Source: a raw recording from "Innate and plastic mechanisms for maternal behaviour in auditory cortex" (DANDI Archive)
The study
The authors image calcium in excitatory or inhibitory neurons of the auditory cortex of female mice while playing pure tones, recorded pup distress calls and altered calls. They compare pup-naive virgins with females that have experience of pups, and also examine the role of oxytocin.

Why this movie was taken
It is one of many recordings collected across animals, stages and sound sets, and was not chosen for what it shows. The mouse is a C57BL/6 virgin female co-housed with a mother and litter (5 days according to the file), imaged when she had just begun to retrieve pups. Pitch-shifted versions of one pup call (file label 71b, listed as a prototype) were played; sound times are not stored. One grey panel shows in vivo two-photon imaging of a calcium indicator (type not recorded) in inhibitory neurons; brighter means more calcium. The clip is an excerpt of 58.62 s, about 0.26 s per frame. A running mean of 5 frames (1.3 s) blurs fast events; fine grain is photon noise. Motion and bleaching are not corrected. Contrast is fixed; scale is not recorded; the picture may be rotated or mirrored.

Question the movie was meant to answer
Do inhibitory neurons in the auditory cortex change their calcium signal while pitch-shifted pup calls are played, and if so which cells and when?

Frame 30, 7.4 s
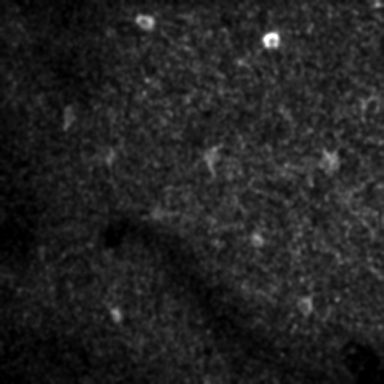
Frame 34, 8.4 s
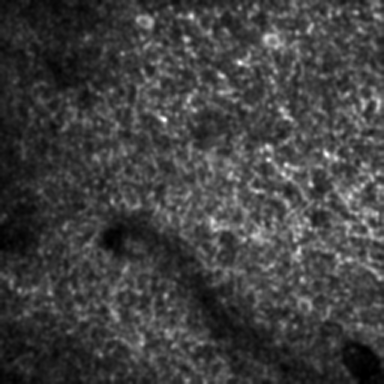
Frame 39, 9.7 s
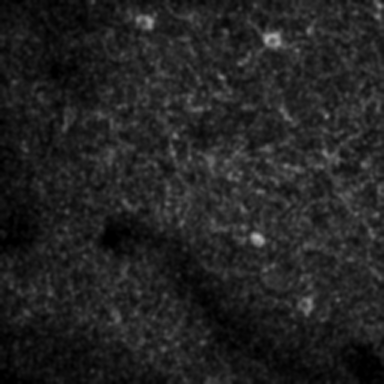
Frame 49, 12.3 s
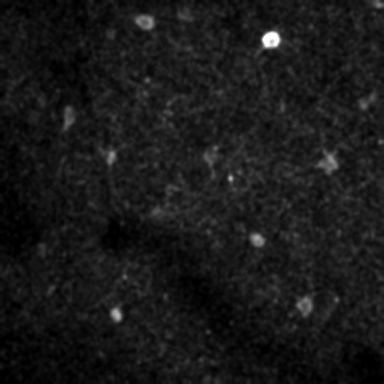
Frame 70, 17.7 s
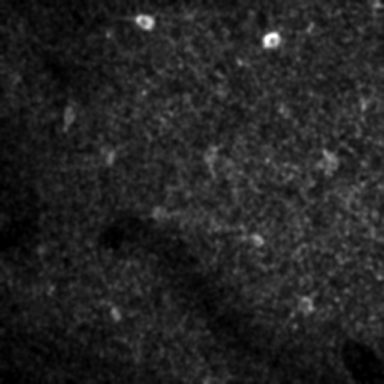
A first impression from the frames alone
One very bright interneuron dims around every event and rebounds after the strong ones. Frames: the cell loses signal while its surroundings rise at about 8.4, 18.2, 38.9 and 48.9 s. Its low point comes at or up to a second after the mesh crest, and it then becomes a thick, partly saturated ring. In the weak third event the loss comes later. Established: interneurons can inhibit one another, and calcium falls when a tonically firing cell is silenced. Inference: this cell may be suppressed by other interneurons and then released. Focus can still contribute in a single cell, and saturation hides the true rebound size.

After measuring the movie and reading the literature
One inhibitory cell dims when its surroundings flash
In the hearing cortex of a mouse that had just begun retrieving pups, one bright inhibitory cell out of 12 lost a quarter to a half of its signal at four of five flashes of the surrounding fibres, perhaps because other inhibitory cells briefly silenced it, as already described in auditory cortex, though a small shift of focus is not excluded.

The test that matters most could not be run: there is no static marker or depth stack, so a small focus shift at the flashes is not excluded. Sound times, cell type and any manipulation are also missing. What follows is one cell in one excerpt.

A sparse field of inhibitory neurons is crossed every 40 frames, about 10.2 s, by a bright mesh of fine processes. The fixed spacing suggests sound trials; that is inference. The brightest ring-shaped cell does the opposite. With no subtraction its core falls to 0.52-0.69 of the pre-event level in four of five events, and its nearly unclipped nucleus to 0.44-0.74. It is the only one of 12 cells dimmed in all four strong events, and the true timing gives the deepest dip of 40 phases. Averaging cannot create this sign, though it blurs the timing.

Several measurements weaken the claim. A wide mask shows no significant dip (p=0.139). In the weak third event the cell is unchanged at the crest and sags two seconds later. It also dips near frame 219 with hardly any mesh, and at other times. Neighbour B falls later, after two events. Fitted soma contrast falls in most cells, strongly in two others, so A is unique only in uncorrected brightness. The rebound follows three of five events and is no larger than at shifted times.

Focus evidence is mixed. For a shift: cell G's best match moves by 2 px at all four dips, and A's pattern matches rest only at 0.60-0.82. Against it: A keeps its ring radius and hollow nucleus, the vessel and B hardly move, and A dims with its ring pattern kept when no mesh is present.

My best guess is that a tonically active interneuron really loses activity (about 65%), and that the mesh fibres inhibit it (about 40%). Dip size does not follow mesh size and the mesh explains at most a third of the variance, so lost excitation or arousal remains open.

The principle is known. Abs and colleagues saw somatostatin axons brighten in auditory cortex while layer 1 NDNF cells were inhibited, and removed the effect by silencing somatostatin output. VIP cells in visual cortex are also suppressed by strong stimuli. The source paper could not be opened; its record does not mention such a cell.

None of five other movies has a clear equal; one bright cell in the same mouse is suggestive in its three strongest events (p=0.026) but not over all eight (p=0.315).

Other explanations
1) Focus or local movement during the event (about 15%). For: at crests G's best match is displaced by 2 px in 4 of 4 dips and I's by 2 px in one; A's centroid moves about 1-2 px; texture at crests correlates only about 0.6 with rest, against 0.84 rest-to-rest; A's outer half-maximum grows 0.4-0.8 px. Against: B shifts by at most 1 px and is not dimmed at the crest; vessel displacement at crests at most 0.5 px, 0.6 px just after; A's best shift is 0-1 px and does not restore its contrast (gain 0.25-0.38); mesh light beside a cell also pulls such fits. A small axial shift affecting A alone is not excluded.
2) Loss of excitation, or arousal or movement (about 17%). For: dips after event 3 and near frame 219 accompany rises in B and N; A correlates -0.33 with B outside events. Against: tight timing at four events; B adds no significant fit (p=0.107).
3) Detector, gain or subtraction artefact (about 3%). Against: present without subtraction; B spared; dark patch 99-125 at crests against 102 at rest; no duplicate frames.
4) Chance in a wandering cell picked by eye: live for event 3 and the rebound; less likely for the four dips, though no p value survives correction for 12 cells except the descriptive phase rank (1 of 40) not doing so either.
5) Bleaching: excluded, since signal recovers.

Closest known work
PMC6226614 (Abs et al. 2018, opened): nearest. In awake mouse auditory cortex, somatostatin axons in layer 1 brighten more with louder sounds while layer 1 NDNF interneurons are increasingly inhibited at the peak of the axon signal; silencing somatostatin output removes this; 13-17 of 133 NDNF cells were significantly inhibited by sounds. Same: auditory cortex, soma signal falling while fibres brighten, within about 2 s. Differs: they know type, layer and sound time, see initial excitation, and tested cause. Left as new here: one uncharacterised cell, in one pup-retrieving female, in a session with pitch-shifted pup calls; no new principle.
PMC7591255 (opened at passages): VIP cells in visual cortex are suppressed below baseline by high-contrast stimuli while SST cells respond. Same opposition, other sense.
PMC6338468 (opened at passages): interneuron neuropil in striatum reports collective activity and precedes somatic rises; opposite sign.
PMC4460767 (opened, no passage matched) and PMC10345144 (opened at passages): no matching event-timed dip in what was seen.

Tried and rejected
Neuropil subtraction as cause: rejected, as the core dips with coefficient 0. Mesh-driven leaky model: at best a third of variance. Single suppressing partner: none reached significance among 12 cells; J and F covary positively (p=0.000, 0.014). Pattern-gain fit as a specific test: not specific, since mesh lowers contrast in most cells, F and K strongly. Centroids as movement evidence: ambiguous under mesh light. Rebound: not above shifted times. Strong-event search in the other movies: no clear repeat.
Processing: the running mean is linear and centred, so it cannot invert a signal; it blurs times by about 0.65 s either way and makes dips shallower. Clipping hides true peaks, so ring dips and rebounds are understated; the nearly unclipped nucleus shows the dip. The excerpt holds 5 events of a longer recording (raw frames 210-443 of 980), so repeatability beyond them is unknown. No projection was used, and motion was not corrected.

